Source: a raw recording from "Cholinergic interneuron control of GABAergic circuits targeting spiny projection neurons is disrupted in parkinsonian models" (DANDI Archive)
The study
The authors compare striatal circuits in brain slices from healthy and Parkinson's-model mice, asking how acetylcholine from cholinergic interneurons acts on GABAergic interneurons that regulate spiny projection neurons.

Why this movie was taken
It is one of many repeated trials made to measure electrically evoked acetylcholine release in control and model mice; it was not chosen for what it shows. This is a control male C57BL/6 mouse (mouse 2, slice 2, field 1, trial 2), 280 µm sagittal slice, two-photon at 920 nm. GRAB-ACh3.0 is a membrane sensor that brightens on binding extracellular acetylcholine. Left: fluorescence, fixed contrast. Right: dF/F against the 3 s before the pulse, black -20%, white +150%. The field is a disc 50 µm across; black corners and central dot are unscanned. A single pulse from a bipolar electrode outside the field is logged at 4.95 s. The clip runs 0 to 12.28 s (240 frames, about 19.5 per s), only the start of 1886 raw frames. Frames are smoothed in time (over 3) and space; fine flicker is photon noise; motion and bleaching are uncorrected. Bright structures are not identified.

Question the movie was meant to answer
Does sensor fluorescence change around a single electrical pulse in control striatum and, if so, when, where and for how long?

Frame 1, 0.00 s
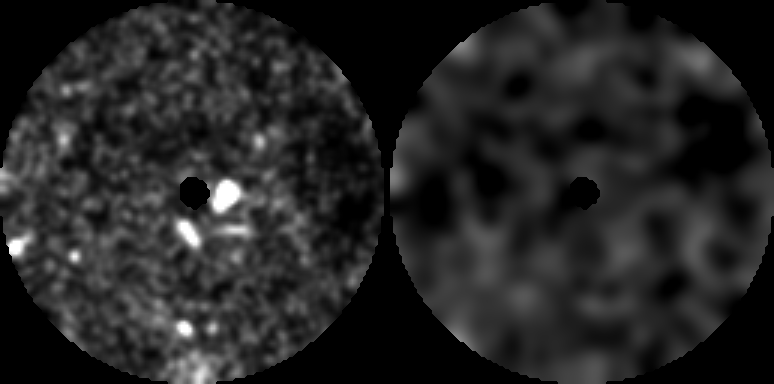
The striatal slice is at rest, about five seconds before the stimulus, with no organised acetylcholine transient in view. The tissue is neuropil, a felt of dendrites, axons and glial processes. From other work, cholinergic interneurons are only 1-2% of striatal neurons, yet their dense axons supply most of the local acetylcholine. In slices they fire by themselves at roughly 3-10 Hz (PMC8878708), and acetylcholinesterase rapidly clears what they release. The transmitter acts on muscarinic receptors and on nicotinic receptors, including those on GABAergic interneurons that inhibit spiny projection neurons (PMC9142149).

GRAB-ACh3.0, built on a muscarinic receptor, reports extracellular acetylcholine reaching the membranes that carry it. Here it gives dim, grainy fluorescence across the neuropil, with a fainter zone along one side that probably holds less sensor membrane, perhaps a cell body. The few intense spots and short rods could be sensor-rich processes or autofluorescent material; brightness alone does not mean release.

The dF/F map is patchy, as expected from photon noise, and on average lies about 6% above the baseline taken just before the pulse, probably because the sensor has not yet bleached. It cannot reveal any tonic acetylcholine, which would be absorbed into the baseline. The single pulse will test whether synchronously excited axons, cholinergic ones among them, raise acetylcholine above this level, and how widely and how long.

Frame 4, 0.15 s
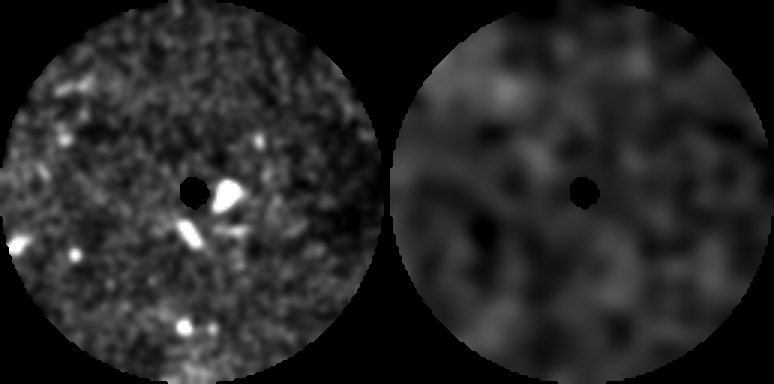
The striatal neuropil stays at rest, with no acetylcholine transient that stands out from noise in these 0.15 s. Small patches of sensor signal rise and fade in different places from one frame to the next. The slightly brighter patch at 0.15 s, in neuropil away from the intense structures, is no larger than this flicker, and averaging over three frames could make a chance fluctuation linger.

The intense spots and rods keep their places and shapes, so the tissue is holding still and none of them shows a release-like change.

This does not mean the cholinergic axons are silent. At a few hertz, a given interneuron might fire once or not at all in so short a window. Release from scattered, unsynchronised boutons, quickly hydrolysed by acetylcholinesterase, would probably be too small and local to separate from photon noise here.

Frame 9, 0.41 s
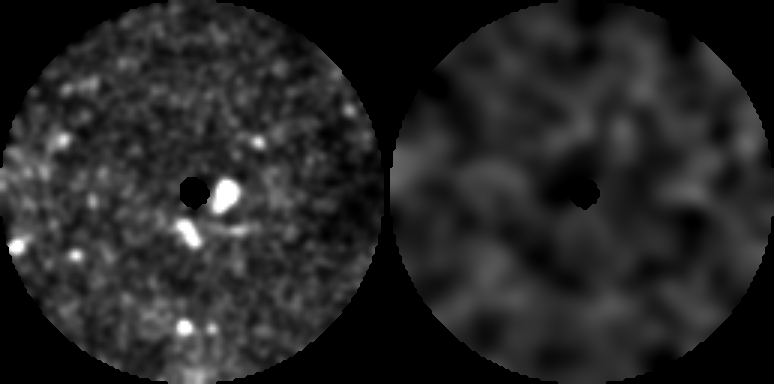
The striatal neuropil is still at rest, with no release event that stands out from the noise. The patch that was slightly brighter at 0.15 s has lost about two thirds of its signal within about 0.1 s, which supports reading it as chance flicker. In other control slices of this study the sensor takes 0.16 to 0.19 s to lose half of an evoked signal, so a real transient would probably have lingered longer. A faint arc of raised signal on the opposite side of the field from the dim zone lasts from about 0.26 to 0.41 s, but it changes shape from frame to frame and is no stronger than patches elsewhere, so it does not count as release either.

The lack of any field-wide rise suggests that the cholinergic axons here are not firing in a large synchronous volley. Individual interneurons may still be firing, with each spike's acetylcholine too sparse or too quickly hydrolysed to detect.

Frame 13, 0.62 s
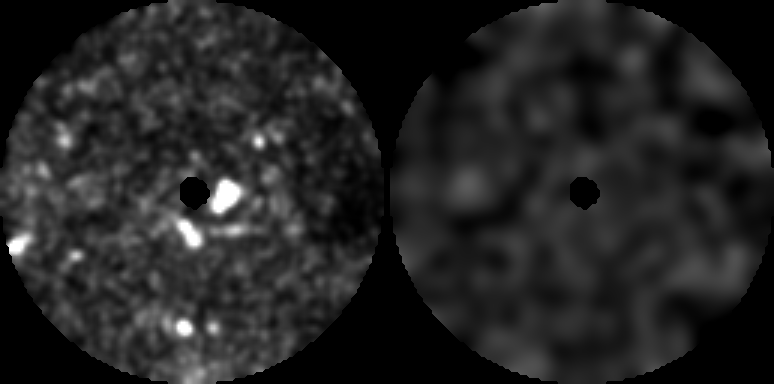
The striatal neuropil remains at rest, with no acetylcholine transient that rises above the noise up to 0.62 s. The faint arc of raised sensor signal breaks up within about 0.1 s, and a small patch near its former position at 0.57-0.62 s is no stronger than the surrounding flicker. If cholinergic axons are releasing here, their output is still too sparse or brief to detect.

The thin process beside the most intense structure looks longer and clearer by 0.62 s, and a bright spot at the field edge becomes more elongated. Neither is matched by a clear local rise in dF/F, and the other landmarks keep their positions, so noise or a very slight focal shift is more likely than growth or acetylcholine binding; half a second is also too short for a neurite to lengthen visibly at this scale. The zone of low sensor signal persists, consistent with a structural difference rather than a passing dip in acetylcholine.

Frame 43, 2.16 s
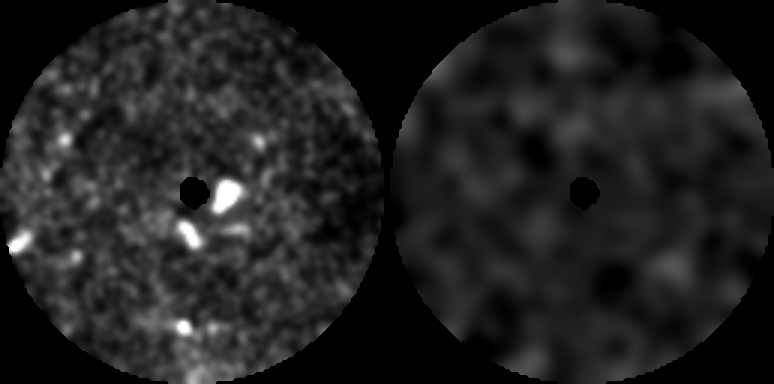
The striatal neuropil stays at rest through 2.16 s, with no acetylcholine transient that stands out from the noise. This stretch says more than the earlier ones: at a few hertz, a spontaneously active interneuron would probably have fired several times in 1.5 s, yet the sensor shows no shared rise and decay. Any ongoing release is therefore probably too sparse, too asynchronous or too quickly hydrolysed to detect, though we cannot tell whether the local axons fired at all. The one shared change is slow: the field drifts down from about 5% above baseline to within about 1% of it, which fits bleaching at the start of a scan better than a fall in acetylcholine.

Weak patches flicker beside the dim zone between 1.39 and 1.90 s, but they shift and are gone by 2.16 s. Where baseline fluorescence is low, a small photon fluctuation becomes a large fractional change, so these are not convincing release.

The thin process beside the most intense structure appears shorter, longer and shorter again while its neighbours stay put, which supports the earlier reading that it was not growing.

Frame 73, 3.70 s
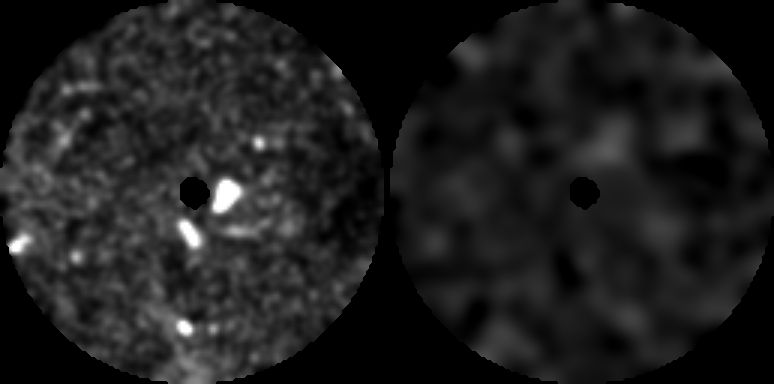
The striatal neuropil remains at rest through 3.70 s, with no acetylcholine transient above the flicker. Weak patches of sensor signal appear in different places at successive moments, mostly around the dim zone. The clearest, in neuropil near the centre at 3.70 s, was not distinct at 3.44 s and has no obvious brightening in raw fluorescence, so it is not yet evidence of release.

This stretch falls within the 3 s used as the dF/F baseline. A steady acetylcholine level would therefore be cancelled out, but a strong, synchronous burst should still stand out, and none does. Any spontaneous cholinergic firing is probably still too scattered to resolve.

A faint thin process near the field edge is clearer in several frames from 2.67 s, while a nearby spot becomes more diffuse by 3.44-3.70 s. With the main landmarks in place, a slight focal drift or noise is more likely than a cellular response.

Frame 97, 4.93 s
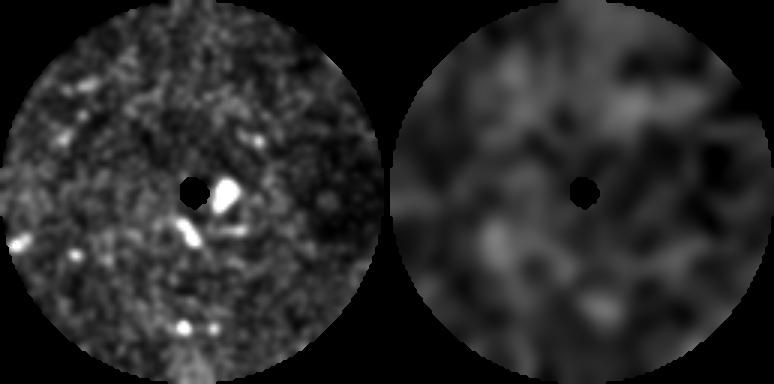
The striatal neuropil stays quiet until at least 4.73 s, with only shifting flicker; then at 4.93 s the sensor signal rises across much of the field, probably the first sign of evoked acetylcholine release. The rise is patchy but broader and stronger than any earlier fluctuation, and raw fluorescence in the neuropil also looks slightly brighter. The zone of low sensor signal and some neuropil near the centre lag behind, while the intense spots and rods show no matching rise.

The label precedes the logged pulse by about 0.02 s, but smoothing over three frames mixes in light collected after it, so this is not evidence of release before stimulation. If the rise persists, the likely cause is that the pulse excited many cholinergic axons together, and their boutons released acetylcholine faster than acetylcholinesterase could remove it. A chance spontaneous burst is possible, and the next frames must show whether the rise grows and lasts.

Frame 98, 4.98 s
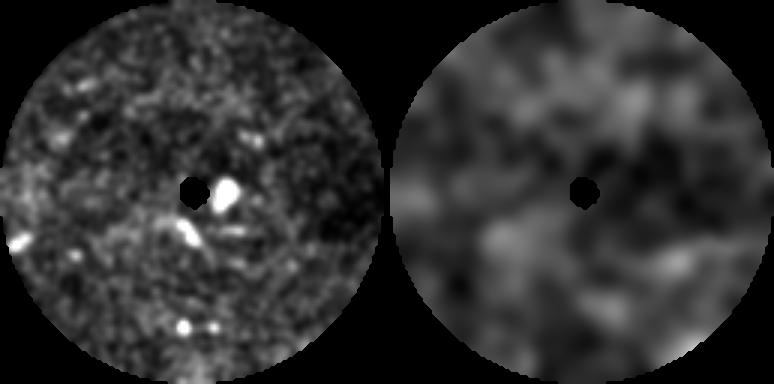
The sensor signal nearly doubles just after the pulse, from about 11% above baseline at 4.93 s to about 21% at 4.98 s averaged over the field, making evoked acetylcholine release far more likely than a chance fluctuation. About half of the field now lies more than 20% above baseline, which no earlier frame approached. The rise is uneven, and both flanks of the dim zone reach about 30%. Consecutive frames share averaged light, but the growth means the newest light is brighter still.

The pulse probably set off spikes in many cholinergic axons at once, and calcium entry triggered vesicle release within milliseconds. Sensor activation is slower, and averaging blurs the onset further. The dim zone has joined the response: its fluorescence is up by about a fifth, in proportion to its low baseline, although the map damps dim tissue and makes it look weaker. That fits sparse sensor membrane there rather than missing acetylcholine. The neuropil between the dim zone and the centre has not risen. The patches do not map individual release sites or show acetylcholine spreading.

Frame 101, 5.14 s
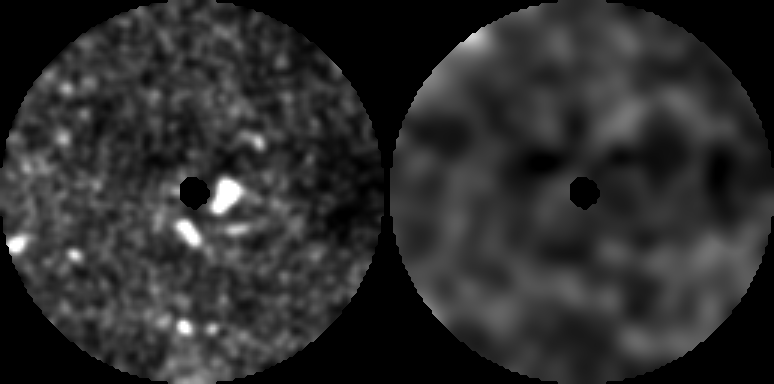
The evoked acetylcholine signal peaks at 5.04 s, about 0.09 s after the pulse, and then begins to fall. The field averages about 23% above baseline at the peak, 21% at 5.09 s and 16% at 5.14 s. The field edge near one flank of the dim zone stays near 40% until 5.09 s and halves by 5.14 s, while the edge on the opposite side rises and falls on nearly the same schedule, so both belong to one response rather than to later release or spread. The tissue shifts by only about 0.1 µm, too little for motion to create a change this broad.

One volley from the cholinergic axons, followed by hydrolysis and sensor unbinding, fits this shape. Other control slices of this study also peak at 5.04 s, even where the response is three to four times larger, so an early peak is normal here and not a product of noise.

The neuropil between the dim zone and the centre stays flat, although its resting fluorescence is as high as its neighbours'. The same patch is silent in the previous trial of this field. It may be a cell body, or fluorescence that does not come from working sensor at the surface.

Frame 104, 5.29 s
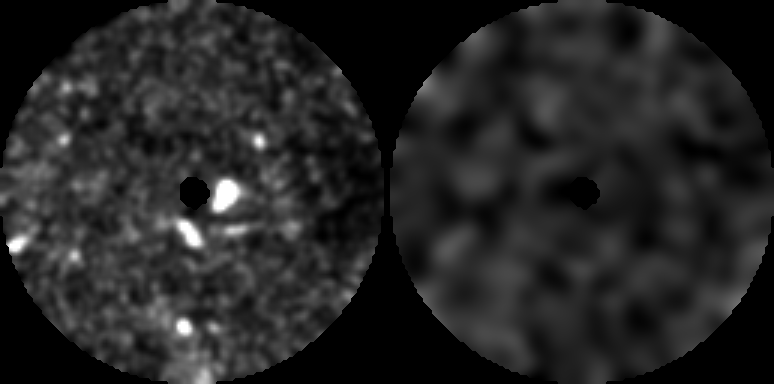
The acetylcholine signal is falling back toward rest across the neuropil, but it has not reached it: by 5.29 s, about 0.34 s after the pulse, the field still averages nearly 6% above baseline, about a quarter of the peak and well above the pre-pulse fluctuation. Half of the peak was lost by about 5.20 s. Patches flanking the dim zone weaken through 5.19 s and blend into the background by 5.24-5.29 s, and the bright field edges fade too, leaving no sign of a plateau or spread there.

This broad rise and fall, timed to the pulse, strengthens the case for one brief evoked volley. Acetylcholinesterase probably removed the transmitter faster than the boutons supplied it, with sensor unbinding setting part of the visible decay. In other striatal slices, blocking this enzyme greatly prolongs the same sensor's response without raising the single-pulse peak (PMC13449880). The fall is as steep here as in control slices with much larger signals, so noise is not what makes it look fast.

The intense structures and their surroundings brighten by only about 7% at the peak and fall with the neuropil. That could be overlapping neuropil light, so it does not mark them as release sites.

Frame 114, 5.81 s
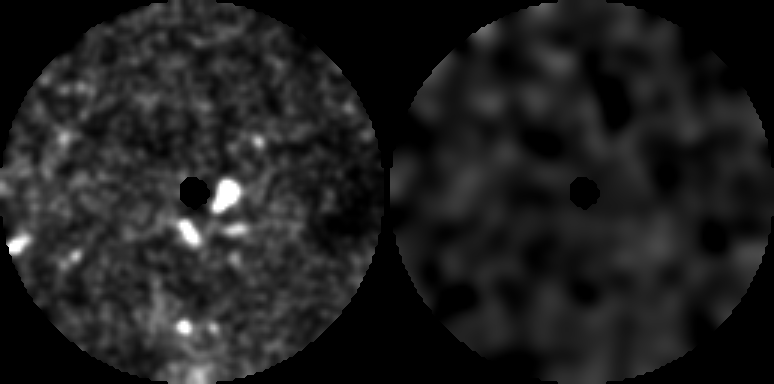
The neuropil carries a weak tail of the acetylcholine signal before it comes to rest. From 5.34 to 5.60 s the sensor still averages about 3-5% above baseline, too faint and patchy to pick out by eye, and by 5.70 s the excess is gone, about 0.75 s after the pulse. No second release event follows up to 5.81 s. The clearest single patch, an elongated one in the dim zone at 5.39 s, has largely faded by 5.45 s; low baseline fluorescence there exaggerates photon noise, so it is not convincing late release.

The evoked signal was therefore brief, with a steep fall and a short tail. One volley whose transmitter was hydrolysed by acetylcholinesterase, with the last sensor molecules unbinding slowly or a little acetylcholine lingering, would fit. In other striatal work, muscarinic autoreceptors limit release (PMC6587740) and interneurons can pause after a burst, but neither can be seen here.

The map looks slightly darker by 5.81 s. That could hint at less tonic acetylcholine, but bleaching, noise or focal drift explain it equally well, especially as one small bright spot has also dimmed.

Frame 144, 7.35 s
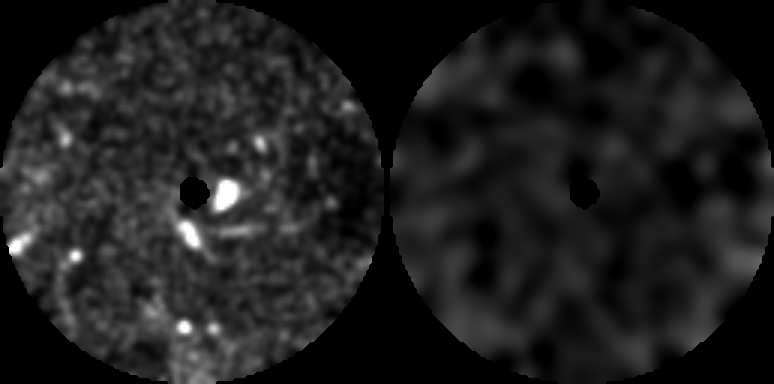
The neuropil stays near its resting acetylcholine level from 5.81 to 7.35 s, so no second release event or sustained plateau is visible up to 2.4 s after the pulse. Weak patches of sensor signal change place and shape between successive views, including those near the centre at 6.06 s and by the field edge at 6.83 s, and none builds into a shared rise. In other striatal work, cholinergic interneurons can pause and then fire a rebound. No synchronous rebound release shows here, although scattered spikes would probably be undetectable.

The map does not darken steadily, which weakens the earlier hint of reduced tonic acetylcholine, though a small change would be hidden by noise.

By 7.35 s the thin process beside the most intense structure looks longer and the neighbouring rod gains a faint tail, without a matching dF/F rise. Slight focal drift bringing more of these processes into the plane is likelier than growth or release.

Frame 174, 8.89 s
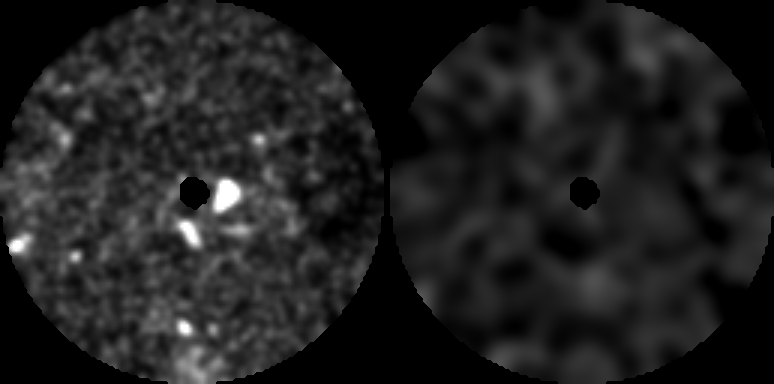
The striatal neuropil stays near its resting acetylcholine level through 8.89 s, almost 4 s after the pulse, with no late release or slow tail above the noise. The clearest rise in sensor signal, a pair of patches flanking the dim zone at 7.86 s, is absent in the view before and gone about 0.26 s later. It is no stronger than pre-pulse flicker, and the low baseline there exaggerates noise.

This long after one pulse, sensor unbinding should be complete, so acetylcholine lingering well above baseline would probably still show. The boutons may be recycling choline and refilling vesicles, but the sensor cannot report that.

The process beside the most intense structure and the rod's tail both fade and return more than once, then are faint again by 8.89 s. That favours noise or small focal jitter over the steady drift suggested at 7.35 s, and still argues against growth.

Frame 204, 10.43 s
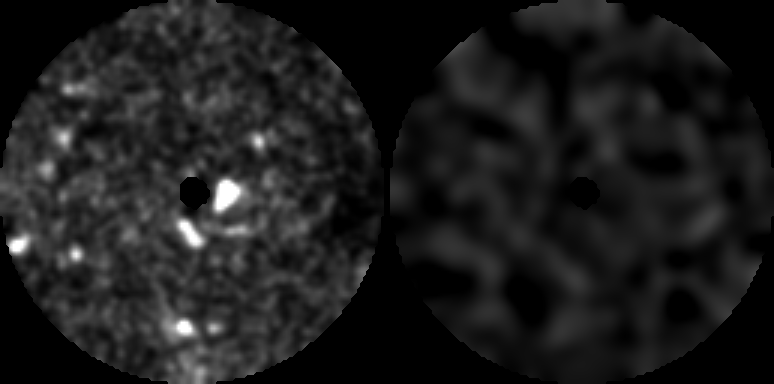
The striatal neuropil stays near its resting acetylcholine level through 10.43 s, about 5.5 s after the pulse, with no delayed release. The clearest patch of sensor signal, at 9.15 s in neuropil away from the dim zone, has largely faded by 9.40 s. A weaker one nearby at 9.66 s differs in position and shape and is gone by 9.92 s, so it is not convincing evidence of a repeatedly active release site. Cholinergic axons may have resumed scattered firing, but any such release stays hidden in the noise.

The map looks slightly dimmer toward 10.43 s, though no more than bleaching, focus or noise could explain, so it does not show that tonic acetylcholine has fallen.

The process beside the most intense structure and a small spot near the field edge both weaken around 9.40-9.66 s and are clearer again by 10.43 s. This loosely shared change fits slight focal jitter better than local acetylcholine binding or growth.

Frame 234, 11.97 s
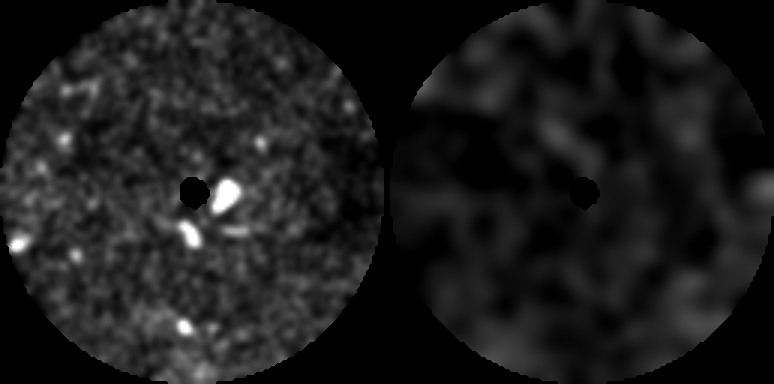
The striatal neuropil shows no late or rebound release above the noise through 11.97 s, about 7 s after the pulse. A curved patch of sensor signal in the dim zone at 11.20 s is gone by 11.46 s. Another, where that zone meets the field edge at 11.97 s, is small and has no matching rise elsewhere, so low baseline explains it as well as release does. Beneath the flicker, the dimming noted at 10.43 s persists: the field now averages about 5% below its pre-pulse level after sinking by just under 1% per second. The intense structures, which barely followed the evoked response, dim as well, so bleaching or slow focal drift is likelier than a fall in tonic acetylcholine.

Across this trial, the only field-wide event remains the rise at the pulse, which peaked near 23%, halved within about 0.16 s and left a tail of about half a second. Brief synchronous release, cut short by acetylcholinesterase, is the likeliest account. One trial without a spike or receptor blocker cannot prove that, and cholinergic axons may still be releasing sparsely.

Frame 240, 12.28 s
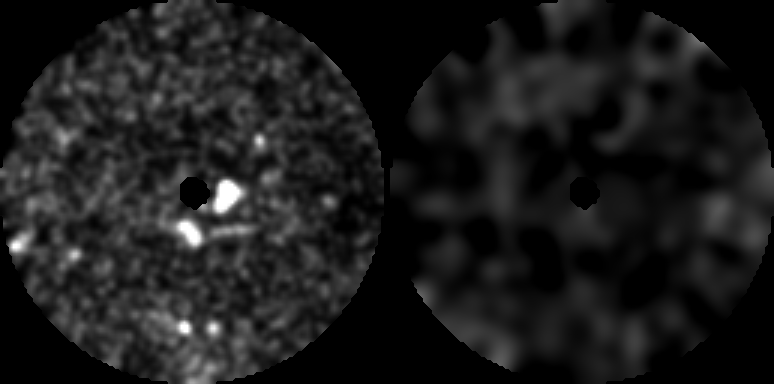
The striatal neuropil ends the clip about 7.3 s after the pulse with no shared late release; its sensor signal lies 5-6% below the pre-pulse level, as slow bleaching or focal drift would leave it. Sensor signal brightens in the dim zone at 12.02-12.07 s and falls by 12.13 s. A weaker patch on the zone's inner flank follows at 12.13-12.18 s, and another appears within the zone at 12.28 s. These successive patches do not form a steadily advancing front, and the low baseline there exaggerates noise, so they are not evidence of acetylcholine spreading.

By 12.28 s the process beside the most intense structure looks longer and a small spot near the field edge is brighter, while spots on the side opposite the dim zone fade. Such opposite changes within 0.3 s fit a slight focal shift or noise better than growth or acetylcholine binding.

The pulse-timed rise therefore remains the only likely release event. Pooling trials would be needed to fix the response of small regions, and to learn whether boutons release again later.

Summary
Striatal cholinergic interneurons supply acetylcholine through dense axons. Spikes trigger vesicle release, acetylcholinesterase clears the transmitter, and GRAB-ACh3.0 brightens where acetylcholine reaches its membrane. From 0 to 4.88 s the neuropil showed only shifting flicker over a slow decline that is probably bleaching. Any spontaneous release was too sparse or asynchronous to detect, and tonic acetylcholine is hidden in the baseline.

At 4.93 s, within the three-frame smoothing of the pulse logged at 4.95 s, sensor signal rose across much of the field. It nearly doubled by 4.98 s and peaked at 5.04 s, about 23% above baseline averaged over the field. The pulse probably made many cholinergic axons release together. Half of the peak was lost by about 5.20 s and three quarters by 5.29 s; a weak tail lasted to about 5.60 s and was gone by 5.70 s. Hydrolysis and sensor unbinding probably shaped this fall.

From 5.70 to 12.28 s no shared second rise appeared, and the field sank to 5-6% below its pre-pulse level, again probably by bleaching or focal drift. The changing visibility of thin processes fits focal jitter or noise better than growth.

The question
Yes: sensor fluorescence changes around the pulse. It first rises in the frame labelled 4.93 s, peaks at 5.04 s, halves in about 0.16 s (time constant about 0.2 s) and stays measurable until about 5.60 s, a visible duration near 0.65 s. It spans most of the neuropil, strongest along the flanks of the dim zone and at parts of the field edge. The dim zone also rises, by about a fifth of its low baseline; a patch roughly 12 µm across between it and the centre does not. The previous trial in this field gave a rise of about 24% with a similar time course and the same silent patch. Smoothing blurs the onset, and release sites cannot be resolved. Timing supports evoked acetylcholine release, but without a spike or receptor blocker the mechanism is not proved.

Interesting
1. The signal halves in about 0.16 s here and equally fast in two fields from another control mouse whose peaks are three to four times larger. The speed of the fall therefore seems not to depend on how much is released. Confidence is fairly high in the timing, low on whether clearance or sensor unbinding sets it. In other striatal slices, inhibiting acetylcholinesterase lengthened the decay without changing the single-pulse peak (PMC13449880); the same test here, with a muscarinic antagonist to reveal non-sensor signal, would separate the two.

2. The neuropil-like patch beside the dim zone has normal resting fluorescence but no response in either trial. It may be a cell body with sensor held inside it, or autofluorescence. The dim zone differs: it responds in proportion to its low baseline, which suggests sparse sensor. Confidence is moderate that the patch is silent, low on why. A structural dye and saturating bath-applied agonist would distinguish missing sensor from missing acetylcholine.

3. The intense spots and rods, taken with their surroundings, rose by only about 7%, following the neuropil. They may be autofluorescent, or sensor-rich but trapped inside cells or already saturated, and overlapping neuropil light could supply the small rise. The brightest are partly clipped in the display, which could hide some change. Confidence is low on identity. Sensor-negative slices, emission spectra, and agonist followed by antagonist would test this.

